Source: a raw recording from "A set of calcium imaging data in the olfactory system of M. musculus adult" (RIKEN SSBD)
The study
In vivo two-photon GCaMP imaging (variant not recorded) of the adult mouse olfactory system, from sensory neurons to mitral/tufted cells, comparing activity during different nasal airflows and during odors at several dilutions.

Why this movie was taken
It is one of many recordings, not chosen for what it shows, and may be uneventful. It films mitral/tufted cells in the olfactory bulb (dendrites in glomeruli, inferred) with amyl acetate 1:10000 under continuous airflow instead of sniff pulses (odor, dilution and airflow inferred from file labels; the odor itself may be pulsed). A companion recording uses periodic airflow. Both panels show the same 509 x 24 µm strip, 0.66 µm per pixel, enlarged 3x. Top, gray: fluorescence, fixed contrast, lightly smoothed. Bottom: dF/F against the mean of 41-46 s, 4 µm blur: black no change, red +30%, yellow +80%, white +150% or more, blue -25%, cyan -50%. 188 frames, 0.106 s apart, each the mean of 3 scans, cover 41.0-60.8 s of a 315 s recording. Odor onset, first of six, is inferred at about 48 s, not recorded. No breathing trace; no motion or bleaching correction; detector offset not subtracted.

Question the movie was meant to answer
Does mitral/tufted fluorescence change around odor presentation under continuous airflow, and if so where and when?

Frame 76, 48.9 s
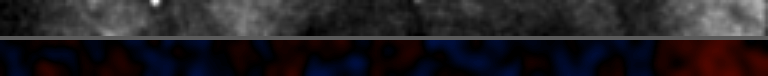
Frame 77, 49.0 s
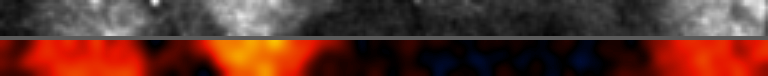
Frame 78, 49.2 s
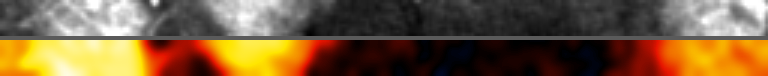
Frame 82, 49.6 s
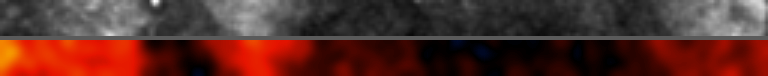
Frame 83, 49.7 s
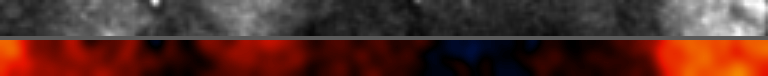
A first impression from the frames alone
Two odor-timed bursts under steady airflow, with a different repeat interval in each tuft group. Seen: all three groups burst near 49.0-49.3 s and again between 49.7 and 50.0 s, although the flow is labelled continuous. Onset-to-onset intervals are about 0.6 s (far), 0.7 s (near) and 0.85 s (inward), at about 0.1 s resolution. No comparable rhythm appears before or after. Established: sniffing normally paces bulb output, so a double burst without air pulses needs another source. Inference: candidates are a transient network or external tufted cell rhythm, glomerulus-specific recovery from inhibition, or residual breathing or valve pressure. The unequal intervals fit one rigid pacemaker poorly.

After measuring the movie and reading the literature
Paired odor bursts under steady nasal airflow
In one odor presentation, all three responding groups of smell-relay dendrites in a mouse brain fired twice although the nasal air was labelled steady, with gaps of 0.6 to 0.9 s that differed by group; because gaps also differ between groups when sniffs are paced by one clock, this does not show that the brain made the rhythm itself.

The cause of this event is untested: no odor schedule, breathing trace or axon-terminal recording is available, and only one of six presentations is in the file.

The observation itself holds. In a recording labelled as continuous nasal airflow, 3 of 3 responding groups of mitral/tufted dendrites fire twice in the one presentation seen. Near rises to 1.41 dF/F, falls to 0.14 and returns to 1.33; far gives 0.67 and 0.62; inward gives 0.69 and 0.30. Baseline SD is at most 0.04, and nothing similar occurs elsewhere in the 20 s.

The intervals differ: 0.61 s far, 0.72 s near and 0.86 s inward at half-rise. The separately decoded gray panel agrees, and the order is stable against pixel noise. Other timing measures narrow the spread to 0.58-0.75 s. Frame averaging and indicator decay acting on a common interval do not reproduce the spread. The groups also change order between bursts, though first-burst differences are smaller than one frame.

The reader inferred that unequal intervals fit one rigid pacemaker poorly. The companion movie, paced by one sniff clock near 0.6 s, speaks against this as a general rule. It also shows two odor bursts, and its far and inward intervals differ by 0.15 s (0.05-0.26). The full order of three groups is less certain there, at 88%.

Some measurements count against a simple shared clock. Near and inward intervals are longer here than under sniffing, while far is unchanged. The near group's second burst is almost as large as its first here, but much smaller under sniffing. Whether the overall spread is larger than under sniffing is not established: the difference is 0.10 s, range -0.01 to 0.21.

The sniff rhythm is absent before the odor (0.003-0.010 against 0.043-0.076 in the companion), so a standing residual sniff pulse is unlikely. Breathing or pressure changes confined to the odor period are not excluded. The quiet strip cannot settle it, because it also loses its rhythm during odor in the periodic movie.

I favor a double odor input filtered by each glomerulus (about 40%), then bulbar rebound (25%), residual flow (18%) and ON/OFF or valve effects (14%). The likely source, Iwata and colleagues 2017, could not be opened; a later paper reports its finding that odor phase shifts are lost without mechanical stimulation. The nearest paper opened shows mitral/tufted cells following odor pulses with cell-to-cell differences. What remains new is a single example of group-specific intervals under a continuous-flow label.

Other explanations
1. Bulbar rebound, or glomerulus-specific recovery from inhibition, during one sustained odor step; about 25%. For: unequal intervals longer than under sniffing in near and inward, changed group order, small second burst in inward. Against: near-equal second bursts in near, edge and far; only two cycles; nothing rhythmic before or after. Not tested directly.
2. Residual breathing or fluctuating nasal flow modulating odor delivery; about 18%. For: plausible interval, no breathing trace. Against: no sniff-period rhythm before the odor, but that does not exclude changes confined to the odor period, and weak regional fluctuations near 0.6-1.4 Hz exist in the continuous movie. The quiet strip is not decisive: in the periodic movie it loses its rhythm during odor too.
3. ON plus OFF bursts, or valve transients; about 14%. For: OFF responses exist in glomerular cells; a small dip at 48.2-48.8 s includes the unresponsive strip (-0.031, earlier seven-frame minimum -0.015). Against: OFF responses were rare there (3% of responding cells, 2% of glomerular regions), yet 3 of 3 groups burst twice here. The dip is weak and uncorrected for drift.
4. Movement, display or splice artefact; under 3%: localized, smooth, same in both panels, no duplicates, not reproduced by averaging.

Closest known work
Nearest opened: PMC9145232 (passages). Mouse mitral/tufted cells couple to 2 and 20 Hz odor pulses, with strength differing between cells and dependent on inhibition. Same: repeated odor input followed differently by different units. Differs: electrophysiology with explicit pulse trains. Left as new here: one example of group-specific burst intervals labelled as continuous flow.
PMC12506969 (opened, passages): second-hand summary of the likely source; same airflow question, no double bursts or intervals in the passages.
PMC3027679 (opened, passages): rat; continuous deodorized airflow gave no slow field-potential rhythm. Agrees with the quiet baseline; no odor in that test.
PMC3578271 (opened, passages): ON and OFF calcium responses in juxtaglomerular cells; bears on the ON/OFF rival, different cells.
PMC8059884 (opened, passages): varied glutamate timing onto mitral/tufted cells with artificial and natural inhalation; not continuous flow.
PMC6397951 (not opened, abstract): glomerulus-specific onset latencies of odor responses.

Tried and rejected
My first reading, that the spread of intervals is nearly twice the sniff-paced spread, is dropped as unproven: 0.26 against 0.15 s, but the difference of 0.10 s has a range of -0.01 to 0.21. The claim of the same order in both movies is narrowed: certain against noise here, 88% in the periodic movie. Automatic interval code in a check failed on the periodic movie (wrong peaks; its periodic bootstrap ranges are invalid) and was replaced in checks. Spectra show weak regional slow fluctuations without a shared breathing peak; rhythms above 4.7 Hz cannot be seen. The unresponsive strip as a flow monitor was dropped, since it fails in the periodic control. The pre-burst dip was noted but not relied on.

